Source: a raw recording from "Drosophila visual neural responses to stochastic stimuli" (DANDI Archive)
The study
The authors image neurons of the motion-detection circuit in the optic lobe of living fruit flies viewing visual stimuli. They alter ion channel expression in single cell types to ask how the timing of excitatory and inhibitory inputs sets the speed tuning of motion detection.

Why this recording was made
It is one of many; others in the set include Tm3 neurons with slowpoke or NaChBac expressed. This is a control female with no manipulation listed (Tm3_GC6f). Tm3 neurons, excitatory medulla inputs to the T4 motion detectors, express GCaMP6f, which brightens as calcium rises. One two-photon fluorescence panel (930 nm excitation), in grey. The clip covers raw frames 10325-11104 of 11369, 4 averaged per frame: 195 frames, 0 to 59.69 s, about 0.31 s apart, assuming 13 Hz (the series header says 3 Hz, taken to be an error). Averaging blurs faster changes. Smoothing 1 px, fixed contrast, enlarged 2x; scale not recorded. Stored frames appear already motion-corrected, so black margins and jumps can occur; bleaching is uncorrected. Stripes or uniform flicker are probably stray stimulus light. The stimulus shown and its times are not stored. The clip was not chosen for its content and may be uneventful; orientation may be rotated or mirrored.

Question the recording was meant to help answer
How does calcium in Tm3 neurons of a control fly vary over time during a visual stimulation session?

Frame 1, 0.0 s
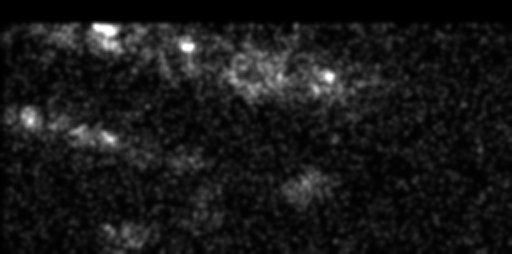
Tm3 neurons are columnar transmedullary cells that carry brightness-increment (ON) signals through the medulla. From other work, L1 releases glutamate, which inhibits Tm3, and light reduces that release. GABAergic inhibition also shapes the ON response, so it doesn't rest on the L1 synapse alone (PMC6845231). As Tm3 depolarises, calcium enters through voltage-gated channels, and its outputs in layer M10 release acetylcholine onto T4 dendrites (PMC5435463). Tm3 arborises in M1, M5 and M8-M10, then sends an axon on to the lobula. T4 compares this fast excitation with other inputs, including inhibition, so the timing of Tm3's rise and fall matters for speed tuning. This unmanipulated fly shows the natural calcium time course against which altered channel expression can be judged.

In this frame, Tm3 processes form an upper chain of patches, a second oblique chain and fainter separate patches deeper in the field. Such spaced clusters fit arbors or terminals in successive neuropil layers, repeated by column, though I can't assign layers without landmarks. A few compact, very bright spots could be calcium-rich varicosities, dense indicator or autofluorescence. One frame cannot show whether this is a resting or an active level; changes over the coming seconds should.

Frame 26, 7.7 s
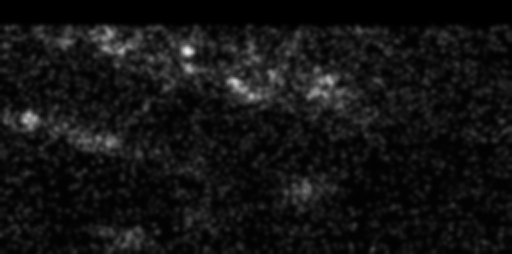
Tm3 calcium drops from one fairly steady level to a lower one at about 4.5 s, across the whole population. Until 4.3 s the arbors stay bright, with beads standing out along the deep edge of the upper chain's middle cluster. Within about 0.3 s that cluster loses a third of its signal and then holds level to 7.7 s. The neighbouring cluster, both compact spots and the second chain step down with it by a quarter to a third. The deeper patches fall less sharply, by a sixth to a quarter.

A step shared by every arbor level fits a change in visual drive. Faint stray light flickers evenly across the field before the step and is steady after it, which suggests a changing or moving stimulus gave way to a static one. With fewer brightness increments, Tm3 would be less depolarised and admit less calcium, and GCaMP6f would follow within about a second. The middle and neighbouring clusters keep much the same outline on both sides of the step, so focus loss is unlikely, and bleaching would not act in one frame. The stimulus itself isn't recorded, so the link is probable, not shown.

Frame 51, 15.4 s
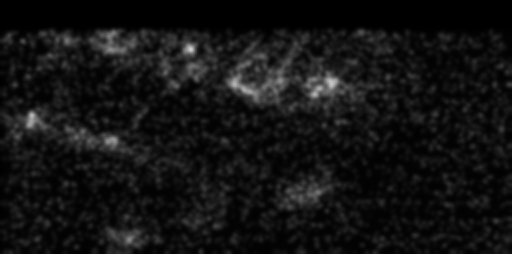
Tm3 calcium rises again across the population from about 8.9 s, holds for some 5 s, then steps back between 13.9 and 14.5 s. The middle cluster gains about half over its trough by 9.9 s and keeps that level until the step, when it returns to the trough within 0.6 s. The compact spots, the neighbouring cluster and the second chain gain by a third to a half in the same window. One deeper patch gains as strongly, the patch beneath the clusters about a fifth. Arbors at all levels therefore follow one shared time course.

A plateau with sharp shared edges fits a block of visual stimulation. Stray light flickers uniformly during the plateau and becomes steady after it, as it did across the previous step. Tm3 responses to one brightening are brief in other work, so a level held for 5 s probably sums many increments, for example as a pattern passes each column. Two other control flies in this set also alternate about 5 s of higher and 5 s of lower Tm3 signal. The middle cluster's outline matches that of the first bright period, so calcium explains the change better than focus does.

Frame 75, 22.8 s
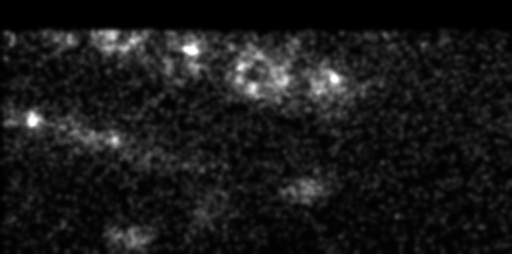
Tm3 calcium stays at its trough until 18.8 s, then rises across the population for a third time. At 19.1 s, within one frame, the middle cluster gains nearly half and the neighbouring cluster and both chains' compact spots rise with it. After a dip near 20.0 s the signal climbs unevenly, and by 22.2 to 22.8 s the compact spots are about twice their trough level. The deeper patches rise more slowly and less, though one gains by about a third.

Together with the earlier bright periods, onsets near 9 and 19 s give a cycle of about 10 s, as in two other control flies, and stray light again flickers as calcium rises. This regularity points to repeated blocks of visual drive. The middle cluster changes form as well as brightness, from a deep-edge band to beads around a dark core. Several Tm3 cells probably contribute to one cluster, and their varicosities can be driven to different degrees as the stimulus changes. Small movements could add to that remodelling, but they would not brighten arbors at every level on a fixed schedule.

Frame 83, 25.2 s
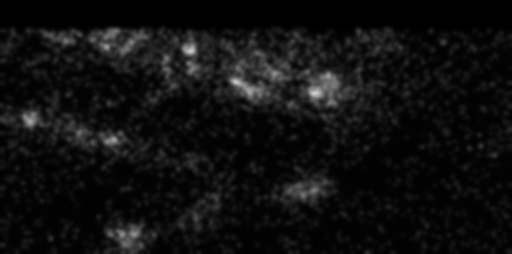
Tm3 calcium makes its largest rise so far and then collapses across the arbors, probably because the stimulus brightens and then ends. The upper arbors and second chain peak near 23.1 s, dip at 23.7 s and peak higher at 24.3 s, when the middle cluster is well above any earlier level. Stray light across the whole field is brightest at 24.0 to 24.6 s, then falls by 25.2 s to below its level at any earlier time. Tm3 signal falls with it, losing about half within a second. That is the order expected if brightening depolarises Tm3 and darkness lets L1's glutamatergic inhibition return.

The varicosities don't peak together. Between 24.3 and 24.9 s the middle cluster's ring fades, while its deep-edge beads peak a frame later and stay bright, and in the neighbouring cluster the brighter bead switches from the outer to the deeper one. The separate sites may belong to different Tm3 cells with slightly different receptive-field positions or response times; a small movement could contribute. The deeper patches change less, so calcium there probably rises and clears more slowly.

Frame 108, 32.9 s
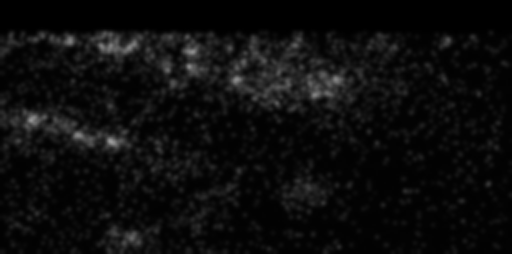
Tm3 calcium reaches its lowest level so far and stays there, with fast clearance in the upper arbors and slow clearance in the deeper patches. The middle and neighbouring clusters reach their floor by about 26.5 s, falling with a time constant of roughly 0.5 to 0.7 s, and settle below their earlier troughs. The second chain's starting spot drops just as quickly and holds a steady residual brightness, probably resting indicator. Both deeper patches decline over several seconds, with a time constant near 3.5 s, and the one below the clusters is barely visible by 31.7 s.

Stray light stays low and steady throughout, so the display has probably ended or gone dark, leaving Tm3 under L1's tonic inhibition. GCaMP6f can fall as fast as the upper arbors do, so the indicator alone can't explain the deeper patches' slower fall; calcium probably clears more slowly there. A thin neurite, clear at 26.5 s, links the upper and second chains. It probably joins arbor levels of one Tm3 cell. No further population rise appears, which fits the loss of visual drive.

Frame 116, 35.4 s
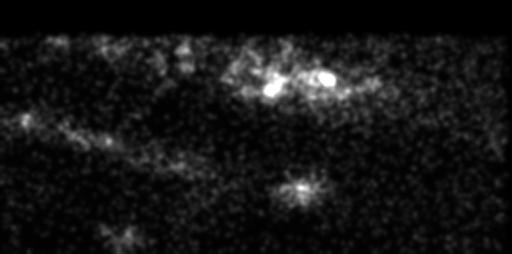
Tm3 calcium jumps in a restricted group of arbors after ten seconds at the floor. Signal stays low until 34.8 s. The outer bead of the neighbouring cluster then brightens at 35.1 s, and by 35.4 s it and a bead at the deep edge of the middle cluster flare, with the surrounding arbor and the deeper patch below them. The two clusters rise about threefold and that deeper patch about fourfold, while the second chain's faint far end rises about fourfold. The rest of the upper chain, the other deep patch and the second chain's compact spots change little.

A rise within a few tenths of a second fits calcium entering through voltage-gated channels, and its spread across depths suggests depolarisation carried along Tm3 cells of one or a few columns. The unaffected arbors keep their outline, so a general focal shift can't be the cause. Stray light shows no field-wide step like those before 25 s; the haze that brightens lies near the active arbors and is probably out-of-focus Tm3 processes. The display therefore probably didn't drive this event, which may be intrinsic activity of the circuit.

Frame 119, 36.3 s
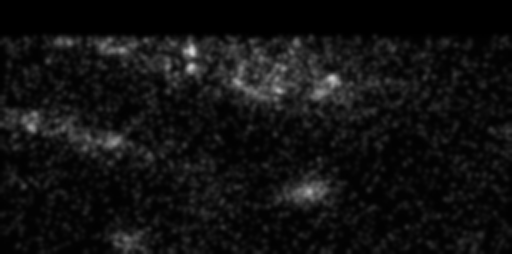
The Tm3 flare ends within about a second, as expected if calcium entry was brief and pumps and exchangers then cleared the calcium while GCaMP6f released it. The beads of the middle and neighbouring clusters are still very bright at 35.7 s. The middle one drops sharply by 36.0 s, and the neighbour's outer bead follows by 36.3 s; both clusters fall with a time constant near 0.4 s. By 36.3 s they keep only a tenth to a fifth of their rise, while the deeper patch below them keeps about half of its own. Calcium probably clears more slowly in those deeper terminals.

The middle cluster passes from a single intense lobe to a ring around a dark core, then back to faint arbor. Because the unaffected chains keep their outline and position pattern, this is better explained by different varicosities, perhaps of different Tm3 cells, holding calcium for different times than by a lost focal plane. A brief movement within the flare could still add to it. The second chain's compact spots and the rest of the upper chain scarcely change, so the transient stays local.

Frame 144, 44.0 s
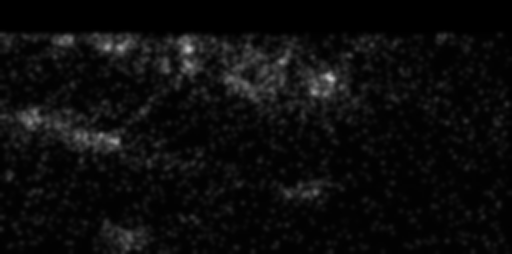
Tm3 calcium returns to the floor after the flare, with no second response in these frames. The upper clusters are back by about 37 s. The deeper patch beneath them takes until about 39 s to lose its remaining glow and then stays dim, while the other deep patch changes little. That local loss fits calcium being cleared from the recently active arbors and GCaMP6f returning toward its resting brightness, rather than bleaching, which should affect both patches. Slow clearance in this deeper patch now follows both the end of the stimulus period and the flare.

A thin neurite joining the upper chain to the far end of the second chain's bright part shows at 37.5 s, again around 40 s and most clearly near 44.0 s. It probably connects arbor levels within one Tm3 cell. Its visibility varies from frame to frame without a trend, as expected of a faint process near the detection limit, and the arbors hold one average outline, so the tissue has not drifted to another plane. The neighbouring cluster's outer bead flickers at 44.0 s with no matching rise below, which is no evidence of renewed drive.

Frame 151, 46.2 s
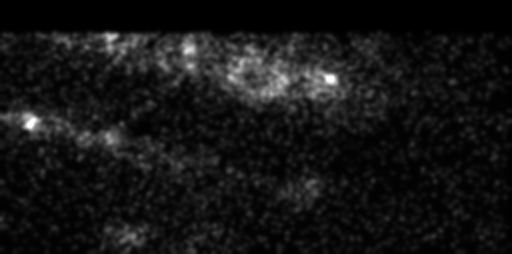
Tm3 calcium rises abruptly across many arbors at 46.2 s, after about two seconds at the floor. Until 45.8 s the clusters only flicker. The middle cluster then doubles as a ring around a dark core, and the neighbour's outer bead and the compact spot starting the second chain become very bright. The upper chain's compact spot, the second chain's faint far end and the deeper patch beneath the clusters rise too, and the other deep patch perhaps slightly.

Onset within about 0.3 s fits calcium entry during a shared depolarisation. It reaches the second chain's starting spot and the upper chain's compact spot, which the 35 s flare largely spared, so more columns are recruited this time. Stray light shows no field-wide step at the onset, so the display is again an unlikely trigger; shared input within the circuit or a change in the fly's state are possible causes. The tissue moves sideways just before, at 45.8 s, but a shift can't make compact spots and separate clusters at several levels brighten together. One frame cannot show whether the signal decays like a transient.

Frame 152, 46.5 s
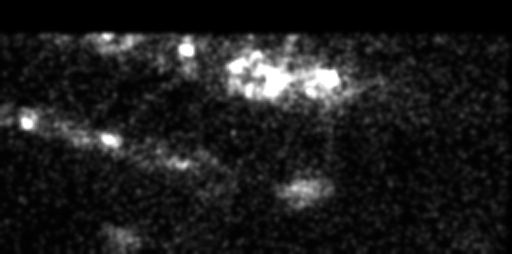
Tm3 calcium surges across much of the visible population, a stronger and wider response than the 35 s flare. Within 0.3 s much of the middle cluster's ring and several of the neighbour's varicosities become intensely bright, at least five and four times their floor, and the deeper patch beneath them reaches about five times its own. The compact spots of both chains more than double, although the second chain's starting spot had already done most of its rise at 46.2 s. The second chain's next bead and far end also flare. Even the other deep patch gains by about two thirds.

The ring keeps its dark core as it brightens, and separate arbors rise together, so calcium entry explains this better than a new optical slice; 46.2 s was the leading edge. The strongest responses are again in the middle and neighbouring clusters and the deeper patch, as at 35 s, so those columns are probably the most excitable or most strongly driven. A faint process runs from the neighbour toward that patch, perhaps a Tm3 axon carrying depolarisation between layers. The brightest beads are clipped, so their peak can't be judged.

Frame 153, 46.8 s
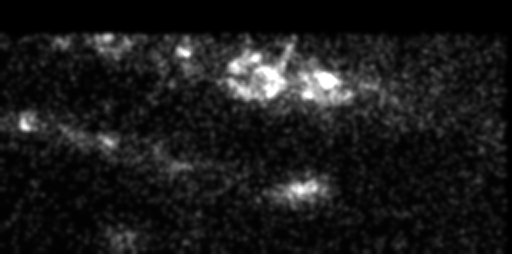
Tm3 calcium begins to fall in the upper arbors while it still climbs in the deeper patch beneath them. Within 0.3 s the middle cluster loses much of its intense signal and separates into a ring of varicosities around dimmer interiors, as expected once calcium entry slows and clearance begins. The neighbour's main bead stays very bright, while the deeper patch gains a brighter centre and reaches about six times its floor. Those deep terminals probably peak later or clear calcium more slowly, though one event can't establish a delay between layers.

The compact spots of both chains and the second chain's next bead dim together, each losing half or more of the rise they made a frame earlier. Since they took part in the surge, this is most simply their own calcium decay. A neurite rising from the middle cluster is now distinct, probably because it too carries indicator and calcium and stands out as the surrounding glare fades. The faint process from the neighbour toward the deeper patch is harder to see in this frame, as a thin process with little indicator would be once its signal drops.

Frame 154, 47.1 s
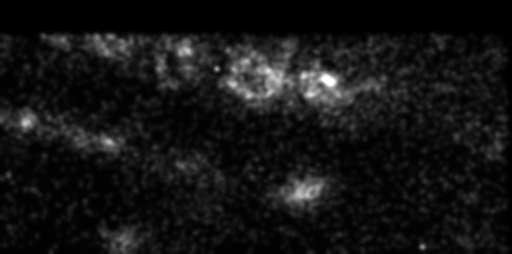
Tm3 calcium is now falling across the whole responding group, about 0.6 s after the surge, as brief entry gives way to clearance and GCaMP6f releases its calcium. The middle cluster fades to a dim ring of varicosities but largely keeps its outline and dark interior, and holds about a third of its rise; the neighbour holds about half.

The deeper patch loses its bright centre and keeps a diffuse glow, with about 70% of its rise remaining, so its peak trailed the upper arbors by about one frame at most. At 35 s its centre faded before the neighbour's bead did, so the two events don't support a fixed delay between layers. The neighbour's outer bead stays clipped while its other varicosities dim. It often stands out between events, so dense indicator or high resting calcium could explain this as well as slow clearance.

The compact spots of both chains are almost back to their floor. The recruited columns therefore recover sooner than the strongly responding clusters, as expected if they took on less calcium.

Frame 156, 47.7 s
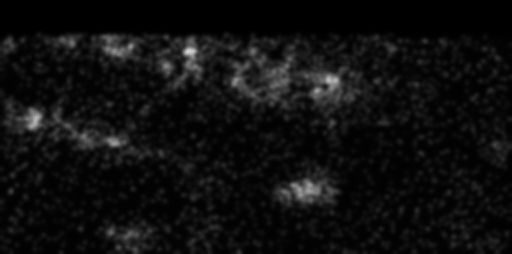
Calcium in the responding upper Tm3 arbors is back near its resting level, about 1.2 s after the surge, while the deeper patch beneath them clears more slowly. The middle cluster fades steadily to a faint, broken ring. The neighbour's outer bead drops out of saturation by 47.4 s, so dense indicator or high resting calcium alone can't explain its earlier persistence; it probably also carried part of the transient. The deeper patch still holds about half of its rise as a diffuse glow, when the upper clusters keep less than a tenth of theirs. It also outlasted the upper arbors after the 35 s flare, so a slower tail there is now a repeated feature, perhaps from weaker extrusion or more calcium buffering in those terminals.

The second chain's compact spots and a bright bead in the upper chain hold their floor brightness, so the fall isn't a uniform loss of focus. The neurite linking the two chains is distinct at 47.4 s and less complete at 47.7 s. Since it flickers this way throughout, and the arbors keep their outline, it doesn't count against calcium clearance as the cause of the fade.

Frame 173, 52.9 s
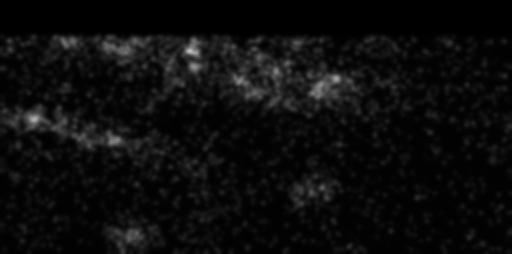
Tm3 calcium stays low in the upper arbors, while the deeper patch beneath them goes on losing the signal left by the 46 s surge. That patch fades unevenly over about five seconds, still clear at 48.6 s, small and dim by 51.1 s and only a sparse scatter at 52.9 s. The other deep patch holds roughly steady, which argues against bleaching.

GCaMP6f should follow falling calcium faster than this, and the upper arbors fell with a time constant under half a second, so the indicator alone can't account for the tail. Slow extrusion, or calcium released from buffers or internal stores in these terminals, could prolong it. After the smaller 35 s flare the glow was nearly gone within about three seconds, so the longer tail here may reflect a larger calcium load. The linking neurite and the outline of the middle cluster flicker between frames, but these changes don't persist or build up, as slow focus drift would. The neighbour's outer bead only flickers, so no new response is evident.

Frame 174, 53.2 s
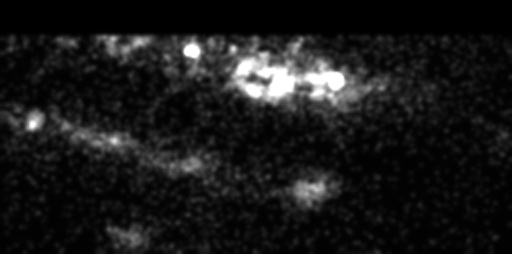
Tm3 calcium surges again, the third such event after those near 35 and 46 s, strongest in the same columns. Within one frame the middle cluster goes from faint, broken arbor to a clipped ring of varicosities around dark gaps, and the neighbour's beads saturate with it. The deeper patch beneath them roughly triples, from a sparse scatter to a compact glow. This third pairing strengthens the idea that those arbors belong to the same Tm3 cells, with depolarisation reaching both levels within 0.3 s. Further columns join: the upper chain's compact spot doubles, the second chain's starting spot gains by two thirds and its far end more than triples. Even the other deep patch rises.

Gaps of about 11 and 7 s show no fixed rhythm. Stray light shows no field-wide step with this surge, so irregular activity within the circuit, or a change in the fly's state, is more likely than the display as the trigger. In other work, activity rises across the fly brain during spontaneous walking (PMC10168698), but behaviour wasn't recorded here. The arbors can evidently respond strongly again after 7 s.

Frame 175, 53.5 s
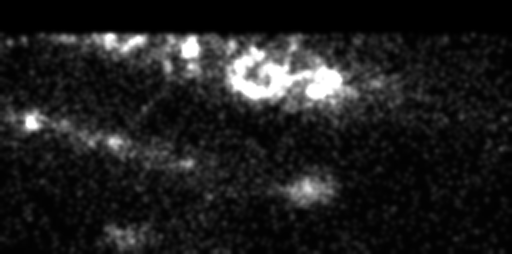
Calcium in the responding Tm3 arbors goes on rising, so entry still exceeds clearance 0.3 s after onset. The middle cluster's varicosities join into a more continuous ring around a dark core, and more of both it and the neighbour is clipped, so the true peak lies above what the frame can show. The deeper patch beneath them is somewhat brighter still and shows no early decay.

Arbors toward the start of both chains now strengthen most. In the upper chain a pair of patches brightens to about two and a half times its floor, small beads appear below the compact spot and the spot itself triples. In the second chain the starting spot more than doubles, and the other deep patch peaks with them. The second chain's far end, nearest the strongly responding clusters, peaked a frame earlier and already fades. Activity therefore seems to reach further columns about 0.3 s after the middle and neighbouring clusters, perhaps by lateral spread through shared inputs. Averaging to 0.31 s a frame limits that order to one step, and a single event can't show that it is general.

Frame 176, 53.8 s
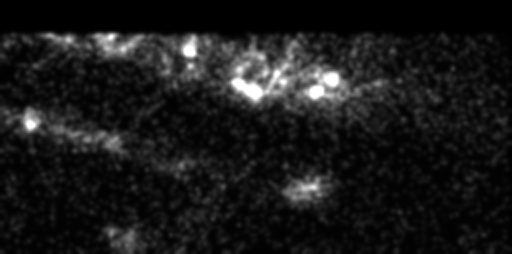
Calcium in the responding Tm3 arbors falls now, about 0.6 s after this surge was first seen, as entry slows and clearance takes over. Most of the middle cluster's ring drops from saturation to a thin, dim outline within 0.3 s, while varicosities along its deep edge stay clipped and lose little. The neighbour's merged signal separates into two saturated beads. Those sites may hold more calcium or simply more indicator, since clipping hides their true decline. Deep-edge beads also outlasted the ring at 24.6 to 24.9 s, so they probably belong to separate varicosities, perhaps of another Tm3 cell, with a slower time course.

The deeper patch beneath them keeps over three quarters of its rise and narrows to bright streaks. This is the third event in which it outlasts much of the upper arbor, which supports slower clearance there, although its changed form limits the comparison.

An oblique neurite now stands out where the ring's saturated lobe had been, so fading glare may have unmasked it. The arbors recruited toward the start of both chains fall as well, so the decay is shared across the responding population.

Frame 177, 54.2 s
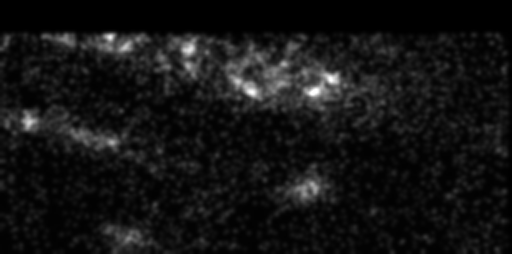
Calcium in the responding Tm3 varicosities is clearing, about 1 s after this surge was first seen. The sites that stayed clipped at 53.8 s now fall as well: the middle cluster's deep-edge pair and the neighbour's two beads all shrink to small bright cores. Dense indicator alone therefore can't explain their persistence; they probably held more calcium, or cleared it later, than the ring. The neighbour's bead left saturation at a similar delay after the 46 s surge, so the two responses share a broadly similar decay.

The deeper patch beneath them changes from streaks to a rounder, diffuse glow. It keeps nearly half of its rise when the middle cluster keeps about a quarter, again consistent with slower clearance there.

The oblique neurite has sunk back into diffuse arbor, as a thin process would if its own calcium had fallen. The compact spots of both chains and the upper arbors beside them dim too. They took part in the surge, so this is probably their own decay, and it shows the clearance running across many columns at once. The other deep patch dims only slightly from its smaller rise.

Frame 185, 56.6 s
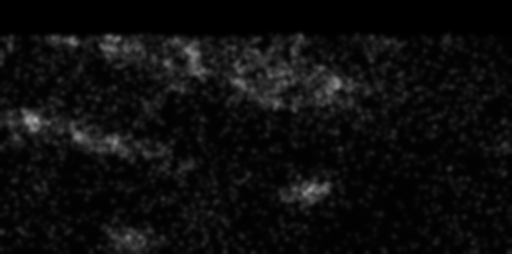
Calcium in the upper Tm3 arbors returns close to rest, with most of the fall over by 54.5 s, about 1.3 s after this surge was first seen. The small bright cores left in the middle and neighbouring clusters drop within that one frame to about a tenth of their rise, then both clusters only flicker as faint, diffuse arbor. The fast fall, with a time constant near half a second, followed by a low plateau fits calcium entry having stopped and clearance nearly finishing, with no new response of that size.

The deeper patch beneath them dims more gently until about 55.4 s, then roughly holds at about a fifth of its rise, still clearer than before the surge. Residual calcium probably keeps it up, as after the 46 s event. A level that stops falling could also be resting indicator, so these frames alone can't settle which it is. The linking neurite shows at 55.1 s and less well later, within its usual frame-to-frame flicker. The second chain and the rest of the upper chain have returned to their floor, and the other deep patch lies only slightly above its own.

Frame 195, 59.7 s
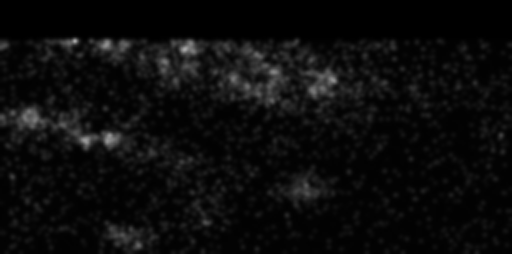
Tm3 calcium stays low in the upper arbors to the end of the clip, with no fourth surge. The middle and neighbouring clusters only flicker. The deeper patch beneath them fades again, from a compact glow to a faint smudge by 59.1 to 59.7 s, while the other deep patch holds. The patch had therefore not settled at a resting level by 56.6 s. A slow local fade follows the 46 and 53 s surges alike, as it followed the end of the stimulus period, which fits residual calcium clearing from these terminals over several seconds.

The linking neurite shows in pieces and runs nearly unbroken from the upper chain to a bead in the second chain at 58.8 s. The near-continuous path strengthens the case for one process joining both levels. The brightening of that bead at 58.8 s is a single-frame flicker and not a calcium response.

Overall, this control fly's Tm3 cells first follow population-wide cycles of probable visual drive until about 25 s, then fall to a low level broken by three brief, irregular surges.

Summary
Tm3 neurons carry ON signals through the medulla. From other work, brightening relieves L1's glutamatergic inhibition, GABAergic inhibition also shapes the response (PMC6845231), and depolarised Tm3 excites T4. Here GCaMP6f reports that calcium in arbors at several levels, probably different neuropil layers.

Calcium shows two regimes. Until about 25 s the whole population cycles together: raised at 0 to 4.3, 9 to 14 and 19 to 25 s, with troughs about a third lower between in the upper clusters. Stray light flickers uniformly in the raised periods, is steady in the troughs, brightens with the largest rise at 24.3 s and then drops, so the display probably ended near 25 s. Calcium in the upper clusters falls to its lowest level by 26.5 s. Three surges follow. The first, at 35.1 to 36.3 s, is confined to the middle and neighbouring clusters, the deeper patch beneath and the second chain's far end. Those starting at 46.2 and 53.2 s are larger and recruit most visible arbors more weakly. Each rises within a few tenths of a second and largely falls within about 1.5 s. The deeper patch fades more slowly each time.

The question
The movie answers this partly. While the stimulus probably ran, Tm3 calcium in this control fly alternated about every 5 s between two levels, a 10 s cycle also seen in two other control flies. The sharp steps near 4.5, 9, 14 and 19 s and the fall at 24.6 to 26.5 s support this. Afterward it stayed low except for surges near 35, 46 and 53 s, which the display probably did not drive.

In the upper arbors calcium falls with a time constant of about 0.4 to 0.7 s, near what the 0.31 s averaging can resolve. Peak sizes in the surges are lower bounds because the brightest varicosities clip. Stimulus content and exact times are missing, stray light is only an indirect marker, and one fly cannot define the control range.

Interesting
1. The deeper patch clears more slowly than the upper arbors, about 1.0 to 1.4 s against 0.4 to 0.6 s after the surges, and about 3.7 s after the stimulus period. Those terminals may extrude calcium more slowly or take on a larger load. I'm fairly sure of the difference, since it repeats four times, and unsure of its cause. Fast volumetric imaging with a calcium-insensitive red marker would test it.

2. The surges always centre on the same columns, but each reaches further: a local flare at 35 s, most arbors at 46 s and, at 53 s, the start of the upper chain most strongly. At 53 s those arbors peak about 0.3 s after the first. This could reflect shared input of growing strength, or lateral spread. I'm fairly sure of the widening and unsure of the delay. Faster imaging with single-cell labelling would separate these.

3. The surges come after stray light has dropped. They may be intrinsic activity released in darkness, or follow a change in the fly's behavioural state; activity rises across the fly brain with walking (PMC10168698). Tissue shifts near them are no clearer than the ordinary movement between surges. I'm unsure. Recording leg movement during imaging in known darkness would test this.

